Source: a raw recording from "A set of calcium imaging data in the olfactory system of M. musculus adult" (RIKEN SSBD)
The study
In vivo two-photon GCaMP imaging of sensory neurons, their axon terminals in glomeruli, and mitral/tufted cells in adult mice, comparing activity during nasal airflow and during odors at several dilutions.

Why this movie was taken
It is one of a series of octylamine recordings; nobody chose it for what it shows, and it may be uneventful. The mouse is alive and tracheotomized, with artificial sniffing, one cycle per 0.6 s (inferred). GCaMP3 reports calcium in olfactory bulb mitral/tufted cells (dendrites in glomeruli, inferred). Octylamine 1:100 (inferred from the file label) is given for 12 s; stimulus times are not recorded, and onset is inferred at about 55 s. Both panels show the same 326 x 24 µm strip, 0.66 µm per displayed pixel. Top: fluorescence, lightly smoothed. Bottom: dF/F against the mean of 48-53 s, 4 µm blur: black no change, red +30%, yellow +80%, white +150% or more, blue -25%, cyan -50%. Frames are 0.094 s apart, each the mean of 3 scans, covering 48.0 to 75.9 s of an 81 s recording. No motion or bleaching correction; detector offset not subtracted. No breathing trace; no structures are labelled.

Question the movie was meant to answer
Does fluorescence in this strip change around the odor exposure, and if so where, when and in what direction?

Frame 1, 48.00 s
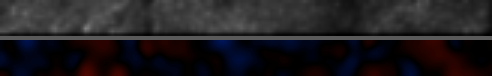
The strip probably crosses three glomeruli of the olfactory bulb, with mitral and tufted cells resting at baseline before odor. Three stretches of finely mottled GCaMP3 signal, each about 80-115 µm long, are divided by a narrow and a wider dim gap; that is about the size of mouse glomeruli, so the mottling is probably tangled dendritic tufts and the gaps periglomerular tissue, though nothing is labelled.

In the mouse, sensory neurons expressing the same odorant receptor converge on a few glomeruli, where they release glutamate onto mitral/tufted dendrites. Calcium then enters through glutamate receptors and voltage-gated channels, and GCaMP3 brightens. Periglomerular and short-axon cells can inhibit these tufts, so an odor may also lower calcium below its resting level. Airflow alone can drive sensory neurons mechanically, so artificial sniffing every 0.6 s may already impose a rhythm. Octylamine, an amine, will test which glomeruli are excited, suppressed or unaffected.

Now calcium sits near its resting level: small patches lie slightly above or below the 48-53 s mean, and neither sign fills a whole putative glomerulus. This patchwork is probably mostly photon noise plus slight tissue movement, and one frame cannot reveal a sniff-locked rhythm.

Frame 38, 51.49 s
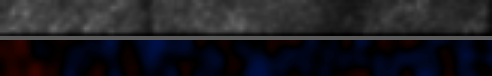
The putative glomeruli are still at rest before odor, but their calcium already follows the artificial sniff. The first and third wax and wane by about 2-3% roughly every 0.6 s, and the middle one by about 1.5% with its own timing. At 49.7 s most of the first glomerulus sits about 5% above the 48-53 s mean while the middle one sits 2-4% below it; at 50.9 s the middle one dips about 4% across nearly its full width. By 51.5 s the strip is patchy again.

Photon noise should follow neither glomerular borders nor the sniff, so my earlier "mostly noise" reading was too strong for whole-glomerulus averages. Sensory neurons and mitral/tufted cells lock to breathing without added odor in other work, with phases that differ between glomeruli and cell types (PMC7378796). Airflow-driven input shared by all tufts of a glomerulus probably explains the rhythm here too. Sideways movement stays below about 0.2 µm, although slight axial movement in time with the sniff remains possible. The dips are not evidence of inhibition: they are small, brief and relative to a mean that includes them. No sustained response has begun.

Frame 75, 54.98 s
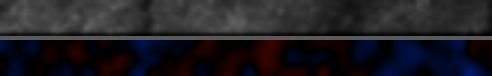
The mitral/tufted tufts remain near resting calcium up to the inferred odor onset, moved only by the sniff, with no octylamine response yet. The third putative glomerulus keeps peaking about every 0.6 s, most clearly at 52.2 s when it reaches about 7% above baseline, with weaker peaks at 52.8, 53.5, 54.0 and 54.6 s. The middle one tends to follow it by 0.1-0.2 s, about a quarter of a cycle. That lag favors airflow-driven activity with a different phase in each glomerulus, because one tissue movement would tend to shift them exactly together or exactly opposite.

From about 53.8 s the average level slips by 2-3% in the third and in the first. At 54.4-54.5 s a shallow dip of about 3% covers the middle and third, and the first dips to about -4% within the next 0.2 s, just as the middle recovers to slightly above baseline. Slow axial drift, a common airflow influence or falling spontaneous drive could each produce this sag. It is no deeper than a sniff swing and begins before the inferred onset, so I would not call it odor suppression.

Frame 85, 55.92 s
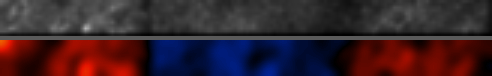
The octylamine response has probably begun, and it splits the putative glomeruli: mitral/tufted tufts in the first and third gain calcium while those in the middle one lose it. The third leaves its baseline at about 55.25 s and reaches roughly 10% by 55.35 s. The middle one falls at almost the same time and from 55.45 s averages about 5-8% below baseline. The first follows from about 55.5 s, at first mainly in the tufts nearer the middle glomerulus, which reach about 10% by 55.6 s while the far tufts stay near rest until 55.9 s.

These changes stop at the dim gaps, which supports the three-glomerulus reading, and their opposite signs argue against shared axial movement or a common airflow effect. Receptors with different octylamine sensitivity probably explain the staggered excitation. The middle dip outlasts earlier flicker and starts before the first glomerulus is strongly active. It is probably suppression, either by periglomerular or short-axon cells or through reduced sensory input.

Within the first, calcium rises unevenly, most at a compact spot about 5 µm wide, perhaps a thick dendrite. Both excited glomeruli ease near 55.7-55.8 s and rise again by 55.9 s, about one sniff after the third's first peak, so the odor drive probably arrives in sniff-timed steps.

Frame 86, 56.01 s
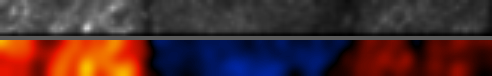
Mitral/tufted tufts in the first putative glomerulus now take up calcium in a sharp surge: in about 0.1 s the glomerulus climbs from an average of 15% above baseline to 40%. The tufts nearer the middle glomerulus jump from about 18% to 50%, while the far ones go from about 9% to 29% and so run roughly 0.1 s behind. So fast a step probably reflects many dendrites depolarizing together, as a strong sensory volley recruits spikes and tuft coupling spreads the depolarization. The third holds at about 12%, so although it responded first it is now clearly the weaker, which suggests that early onset and response strength are set separately here.

The middle glomerulus stays about 7-8% low and does not clearly deepen as its neighbour surges. Inhibition driven by the first could lag or be saturated, or GCaMP3 may report little below resting calcium.

Inside the first, a band about 10 µm wide between the far and near tufts rises much less than those on both sides, as it already did in the previous frame. It could be sparsely labelled neuropil or a border between two glomeruli, so my count of three is less secure.

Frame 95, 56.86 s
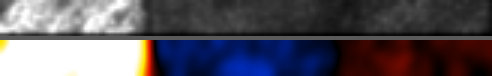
Mitral/tufted tufts in the first putative glomerulus keep loading calcium, averaging about 100% above baseline by 56.2 s, 120% by 56.3 s and past 150% nearly everywhere by 56.7 s. Fluorescence itself still brightens slightly, to roughly 200% by 56.9 s, so the climb is slowing. Calcium entry probably outpaces its removal across sniffs, and GCaMP3's slow decay smooths the sum.

The weakly responding band catches up within about 0.4 s, which weakens my suggestion of a border between two glomeruli; late-recruited or sparsely labelled tufts in one glomerulus fit better.

The middle glomerulus stays about 7-10% low while its neighbour's signal rises about fivefold from 56.0 s, so suppression does not visibly scale with that excitation. Saturated inhibition or a limited GCaMP3 range remain possible.

The third stays weak, at about 7-12%, easing near 56.3 and 56.9 s around a peak at about 56.5 s. With its peaks at 55.4 and 55.9-56.0 s, that spacing matches the sniff, as its rhythm at rest already did, so its weak odor drive is probably renewed with each cycle.

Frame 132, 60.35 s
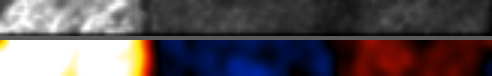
The first putative glomerulus has moved from its surge to a slowly sagging plateau. Judged from fluorescence, its mitral/tufted tufts peak at roughly 210% above baseline near 57.4-58 s and decline gently to about 185% by 60.35 s. The loss is mainly in the tufts nearer the middle glomerulus, which fall from about 205% to 170%, while the far tufts stay near 200-220%. With odor presumably still on, receptor adaptation or presynaptic inhibition of sensory terminals probably trims the near tufts' drive. Bleaching would not pick out one side.

The middle glomerulus stays below baseline but its dip shallows steadily, from about 7-8% near 57 s to about 2-6% by 60.35 s, with small sniff-timed swings. Persistence over five seconds strengthens the suppression reading but cannot separate inhibition from reduced sensory input.

The third weakens to about 4% by 58.0 s, pulses weakly at about 57.7, 58.4 and 59.0 s, and from about 60 s begins a new climb, reaching roughly 10-15%. The pulses lie about one sniff apart, so its remaining drive is probably sniff-locked, and the late rise continues across a sniff cycle.

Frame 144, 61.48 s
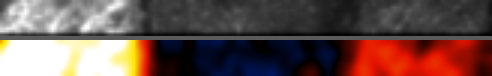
Mitral/tufted tufts in the third putative glomerulus now build a second, slower response, from about 11% above baseline on average to 27%, with stretches near 35%. The side facing the middle glomerulus leads in size, at about 31% when the far side is at 23%, but both sides climb together from about 60 s. The rise continues through nearly two sniff periods without an obvious fall, so sniff phase alone cannot explain it, and slow recruitment fits better. Sensory drive may be accumulating over sniffs, or local inhibition may be relaxing. One small patch stays within about 5% of baseline, perhaps tufts that are not recruited.

The middle glomerulus touches baseline at 60.6 and 61.2 s, about one sniff apart, and otherwise lies 2-5% low, so its suppression has weakened further or is masked by a slow baseline change.

The first glomerulus continues its slow decline. The near tufts lose about a tenth of their signal and dip at 60.7 and 61.3 s, recovering between, so sniff-timed drive is visible on top of the plateau. The far tufts remain higher but are also starting to sag.

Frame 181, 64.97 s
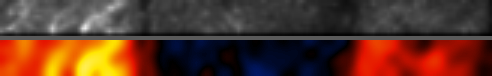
The first and third putative glomeruli now part ways: calcium in the first falls well below its plateau, although octylamine is presumably on until about 67 s, while the third keeps climbing. In the first, the tufts nearer the middle glomerulus decline first, from about 62 s, and both parts meet near 80% by 63.8 s. The far tufts, last to start, then fall fastest, from about 85% to 50% in half a second and to about 40% by 65.0 s. The near tufts ride down in sniff-timed pulses, peaking at about 94% at 64.1 s and 85% at 64.8 s, and stand at about 70%. The divide lies close to the band that lagged during the surge, which revives the possibility of two glomeruli.

The third peaks at about 40% near 63.5 s and then eases to about 25%. Growth in one glomerulus during decline in its neighbour argues against bleaching and against odor ending early. Adaptation of strongly driven sensory neurons probably weakens the first's input; habituation in other mouse work is largely peripheral (PMC4585128). Presynaptic inhibition is an alternative.

The middle stays only about 0-4% below baseline, with no step as its neighbour's excitation more than halves, further evidence that it does not simply track that response.

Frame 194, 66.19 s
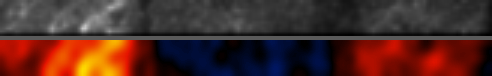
Octylamine-driven calcium is now fading in both excited glomeruli, about a second before the inferred odor end. In the first, mitral/tufted tufts farthest from the middle glomerulus roughly halve again, from about 40% above baseline to 20%, in two steps near 65.4 and 66.0 s. Tufts nearer the middle instead peak once per sniff, at about 77% at 65.3 s and 68% at 66.0 s, and sit near 50% now, in a trough. Because GCaMP3 itself decays slowly, these pulses show the near tufts are still being driven with every sniff while the far ones lose their drive. The divide stays at about the same place, which strengthens the possibility of two glomeruli, though uneven recruitment within one remains possible.

The third eases from about 25% to 17%, so both excited glomeruli are now declining; falling delivery and adaptation are both possible.

The middle swings between about 4% below and 4% above baseline, peaking around 65.4 and 66.0 s, nearly in step with the near tufts. That shared timing favors sniff-driven input or light spilling from its bright neighbour over inhibition alternating with the neighbour's excitation. Little of the initial dip remains visible.

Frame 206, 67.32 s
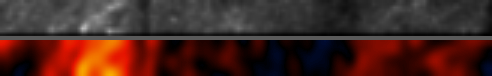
The first putative glomerulus is now sharply divided: its far mitral/tufted tufts return almost to resting calcium, to about 6%, while tufts nearer the middle glomerulus still average about 45% and have just peaked at 53%. With odor due to end at about 67 s, the near tufts are still being driven: they pulse at 66.6 and 67.1 s and dip to 35% at 66.95 s. Slower calcium removal could not produce such fresh rises.

These pulses continue a train about 0.6 s apart that reaches back at least four seconds, so sniff-locked activity is well supported here. The middle glomerulus follows nearly in step, dipping with the near tufts at 66.95 s and returning toward baseline near 66.6 and 67.2 s. The far tufts are slightly higher during that trough. Their weak rhythm runs roughly 0.2 s out of step with the near tufts, which supports separate input to the two groups.

By 67.3 s the middle glomerulus's half facing the first has risen to about 5% above baseline and the other half to about zero. Suppression may be lifting, but this could be one more cycle. The third eases to about 10-15%.

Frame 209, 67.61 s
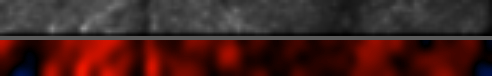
Mitral/tufted tufts near the middle glomerulus have now probably lost most of their octylamine drive, as their average calcium falls from about 45% above baseline to 20% in 0.3 s. A drop this steep, with a half-time of roughly 0.3 s, may be close to GCaMP3's own decay, so these tufts evidently can clear calcium quickly. This weakens slower removal as the reason they outlasted the far tufts. A sniff-phase trough is due about now and may add to the fall.

The middle glomerulus changes the opposite way, stepping across its whole width to about 7-9% above baseline by 67.5 s and staying there. It had dipped at this sniff phase before, so this is not simply another cycle. The same upward step comes near 67 s in two repeat recordings with the same timing, close to 12 s after the dip began, so it probably marks suppression lifting when the odor ends. At about 12%, the step exceeds the initial dip, which could mean rebound firing, as other work finds in mouse glomeruli suppressed by odor (PMC13066794), or suppression that persisted under a slowly rising baseline. No sideways jump accompanies it, although the patch and gap-side strip that rise most could be exaggerated by earlier drift.

The third stays at about 10%.

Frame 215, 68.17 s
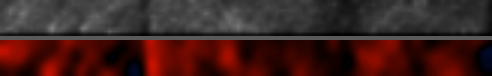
Mitral/tufted tufts near the middle glomerulus have now fallen almost to rest: their average calcium drops from about 20% above baseline to 6%, with a few brighter spots. The decline slows at 67.7-67.8 s, about one sniff after the 67.1 s peak, before resuming. A last weak sniff-driven input could cause that pause, but it barely exceeds flicker. The outermost tufts turn upward again at the very end.

The middle glomerulus stays above baseline through more than a full sniff cycle, averaging about 8-14%, so sniff phase alone cannot explain its reversal. Its half facing the first rises most, to about 10-17%, while the other half stays nearer 5-10%. Lifted inhibition with rebound firing, or a weak off-response, probably produces this.

Movement has a smaller part. The tissue has drifted sideways by nearly 2 µm, mostly between 58 and 66 s, so the strip beside the narrow gap looks too bright and the gap's opposite edge too dim against the early baseline. That drift accounts for part of the rim's excess, but it was already complete before the reversal at 67.4 s and leaves the interior average almost unchanged. Axial drift is not excluded.

The third remains at about 10-13%.

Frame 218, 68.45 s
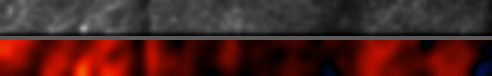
Mitral/tufted tufts in the first putative glomerulus gain calcium again, more than a second after the inferred odor end. The outermost tufts lead from about 68.2 s, with the compact spot, perhaps a thick dendrite, rising by 68.36 s to about 40%. The tufts nearer the middle glomerulus follow from 68.36 s and average about 20%. The far tufts, which lost their response first, now rise as early as any, so they were evidently still excitable.

The same renewed rise appears at 68.1-68.4 s in two repeat recordings, so it belongs to the odor sequence and is not a chance event. Glomerular mitral/tufted dendrites show responses after odor offset in other mouse work too (PMC13066794). Release from inhibition or from sensory adaptation could probably drive it, as could residual odor carried by the sniff.

The middle glomerulus loses much of its elevation, from about 10-13% to 5%, as its neighbour rises. This could mean renewed inhibition or its own sniff trough, but it does not fall below rest. Movement bringing a bright dendrite into focus could also explain the spot, though less easily the spreading rise or its repetition in other recordings.

The third stays at about 10-15%, within its recent flicker.

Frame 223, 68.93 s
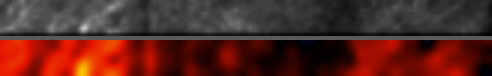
Mitral/tufted tufts in the first putative glomerulus now fire a second, stronger calcium pulse, nearly two seconds after the inferred odor end. After the 68.4-68.5 s peak, calcium eases to roughly 12% above baseline by 68.74 s, then climbs within 0.2 s to about 30-35% on average, with the compact spot near 65%, and is still rising. The pulses come about one sniff apart. The first began in the outermost tufts and spread inward over 0.1-0.2 s, but this one starts nearly everywhere at once, so a fixed spreading order is not established. Sniff-driven input fits the timing; sideways movement in step with the sniff is below about 0.1 µm here and cannot explain it, though axial movement may add a little.

Growth from one pulse to the next fits poorly with simple washout of residual odor. Recovery from adaptation or presynaptic inhibition, or an off-response, could explain it. Later odor delivery than inferred is less likely, because the middle glomerulus was already released near 67.4 s.

The middle glomerulus moves oppositely, rising to about 10-15% as the first dips, then easing, mainly in its half facing the third. Alternating inhibition is possible, but a different sniff phase could produce a similar exchange. The third stays at about 15%.

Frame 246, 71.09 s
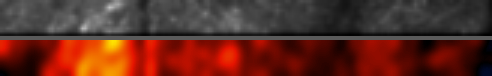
Mitral/tufted tufts nearer the middle glomerulus turn their after-odor pulses into a strong second response made of sniff-timed pulses. Their average calcium peaks at about 55% above baseline at 69.1 s, 76% at 69.7 s, 74% at 70.2 s and 78% at 70.8 s, with troughs of about 40-50% between, and eases to 50% now. The peaks lie about 0.6 s apart, so each sniff renews the drive. Lasting some four seconds past the inferred odor end, this is not simple slow GCaMP3 decay, and repeat recordings show the same return. Falling odor could release sensory neurons from adaptation or depolarization block, or inhibition could lift; residual odor may contribute.

The far tufts pulse on the same sniffs but weaken, from about 28% at 69.0 s to 19% at 70.7 s, and by 71.1 s most are near 10% except at the outer edge. The far-near split thus returns, again favoring separate glomeruli or distinct tuft groups.

The middle glomerulus stays at about 4-10%, peaking mostly in its neighbour's troughs, then jumps to about 17% near 71.0 s as the neighbour eases. Alternating inhibition or opposite sniff phase fits. The bright gap-side strip reflects earlier drift in part. The third stays at about 15-18%.

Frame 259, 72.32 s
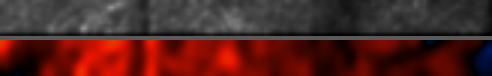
The second response in the first putative glomerulus is now running down as a series of sniff-timed pulses. Average calcium in the tufts nearer the middle glomerulus peaks at about 57% above baseline at 71.4 s, drops to 30% by 71.75 s, recovers only to 47% at 72.0 s, and falls to 26% by 72.3 s. The far tufts join the first pulse, reaching about 20%, but barely join the second, at about 12%, so their drive probably fails sooner again.

The middle glomerulus runs in opposition: it averages about 16% near 71.1, 71.7 and 72.3 s, and about 8% at 71.3-71.4 and 71.9 s. The shared 0.6 s spacing makes sniff-locking convincing. The opposite timing could reflect alternating excitation and inhibition, or simply airflow-driven input with a different phase in each glomerulus. Cyclic sideways movement is an unlikely cause, since any sideways shift in step with the sniff is well below 0.1 µm in these two glomeruli. Axial movement is harder to exclude.

The third peaks with the first at about 71.4 s, at 18%, then eases to about 8%, its outer edge falling below baseline.

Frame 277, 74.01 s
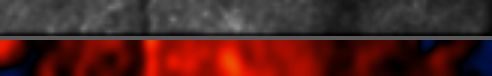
Mitral/tufted tufts nearer the middle glomerulus lose their second response pulse by pulse: average calcium peaks at about 38% above baseline at 72.6 s, 31% at 73.2 s and 22% at 73.7 s, and now falls to about 11%. Peaks about one sniff apart fit a sniff-driven input that weakens each cycle, probably as the off-response or residual odor runs out.

The middle glomerulus peaks in every trough of its neighbour, at 72.9, 73.5 and 74.0 s, and now averages about 23%, its highest yet. Weakening inhibition or its own late drive could raise it. At each peak its fine puncta stand out more, which could mean axial movement. However, every part of the glomerulus brightens together, by about 2-11%, while the dim gaps scarcely change, and axial movement should dim some structures as it sharpens others. A real calcium rhythm is therefore the better reading, with axial movement a possible addition. Opposed timing alone still does not show inhibition, since each glomerulus may have its own sniff phase.

The third averages about 5-10%, in step with the first. Its outer edge and a patch of far tufts are slightly below baseline, possibly through slow drift.

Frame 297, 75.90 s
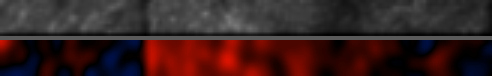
Mitral/tufted tufts in the first putative glomerulus have returned to about resting calcium, nine seconds after the inferred odor end. Those nearer the middle glomerulus fade from about 10% above baseline to zero, slightly below it beside the gap. The below-baseline edge may be late suppression, but the middle's rim across the gap stays raised, so the remaining 2 µm sideways drift fits better.

The middle glomerulus keeps cycling: it peaks at 74.67, 75.24-75.3 and 75.8-75.9 s at about 15-20%, and falls to about 8% between. Because these swings continue after the first has largely stopped pulsing, alternating inhibition from it becomes unlikely. The middle already followed the sniff at rest, by about 1.5%, so its own airflow-driven input, now about three times stronger, is the likelier source. Stronger sniff swings in the middle after odor also appear in two repeat recordings. Axial movement may add to them. Conversely, the first's fading pulses were mostly real calcium, since movement alone should have continued.

The third averages about 3-10%, opposite the middle. Slow drift cannot be excluded, so the middle's remaining average elevation is not secure evidence of an off-response, although its step at odor end is harder to dismiss.

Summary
Odor-driven sensory axons excite mitral/tufted tufts within glomeruli, while local interneurons can suppress them. Here three putative glomeruli already follow the 0.6 s sniff by 1-3% at rest, then respond differently to octylamine from about 55.3 s. The third rises first, by 55.35 s, but stays near 10% until a slow climb that starts at about 60 s and peaks near 40% at 63.5 s. The first surges from 55.9 s, exceeds 150% by 56.7 s, peaks near 210% by fluorescence at about 57.5 s, then sags. From 62 s it falls steeply in sniff-timed pulses while odor is presumably still on, probably through adaptation or presynaptic inhibition, and from 64 s its far tufts lose calcium faster than those nearer the middle glomerulus. The middle drops 5-8% by 55.45 s, creeps back toward baseline, and steps about 12% upward near 67.3 s. After the inferred odor end the first nearly recovers by 68.2 s, then responds again in pulses one sniff apart, reaching 75-80% in the near tufts at 69.7-70.8 s, and returns to rest by 75.9 s. Late sniff-timed cycling in the middle is probably mostly calcium, since the whole glomerulus brightens together and the gaps do not.

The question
Yes: fluorescence changes around the exposure, in opposite directions in different places. The first putative glomerulus increases strongly, from near baseline at 48.00 s to above 150% at 56.86 s, with decline at 66.19 s, renewed pulsing at 68.93 s and recovery at 75.90 s. The third increases modestly, to about 40% at 63.5 s and 17% at 66.19 s. The middle decreases by 7-10% at 56.86 s and only about 3% at 66.19 s, then ends about 14% raised at 75.90 s, where slow axial drift could contribute. Two repeat recordings of the same strip with the same timing show the early dip, the surge, the late third peak, the upward step near 67 s and the after-odor pulses, so the sequence is stimulus-linked and not chance. The dip-to-step interval of about 12 s matches the exposure. Unrecorded stimulus times and the lack of an airflow-only control still leave odor itself unproven as the cause. A 2 µm sideways drift distorts values at the gap edges, and display saturation and unsubtracted offset limit amplitudes.

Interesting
1. The first glomerulus responds again from about one second after the inferred odor end, in growing, then fading sniff-locked pulses that recur in repeats. In other mouse work, mitral/tufted dendrites respond after odor offset and circuit inhibition may contribute (PMC13066794). Release from adaptation, depolarization block or inhibition could explain it, or residual odor. I am confident calcium rises, but unsure why. Record odor with a photoionization detector, log sniffs, vary duration and concentration, and image sensory terminals alongside.

2. The far tufts lag at onset, hold their plateau longer, then lose calcium faster than the near ones, and fail sooner again afterward. They could be two glomeruli or distinct tuft groups within one. The split is fairly secure and recurs in repeats; its anatomy is not. Trace borders in a z-stack with labelled sensory axons, and label single cells sparsely.

3. The middle glomerulus's dip neither deepens as its neighbour's signal rises severalfold nor tracks that signal's later fall, yet it ends in an abrupt upward step. This could mean saturated inhibition, reduced sensory input, or limited GCaMP3 range, with rebound at the end. I am fairly confident of suppression, not its mechanism. Use a calcium-insensitive motion reference, image its sensory input, and block GABA receptors locally.

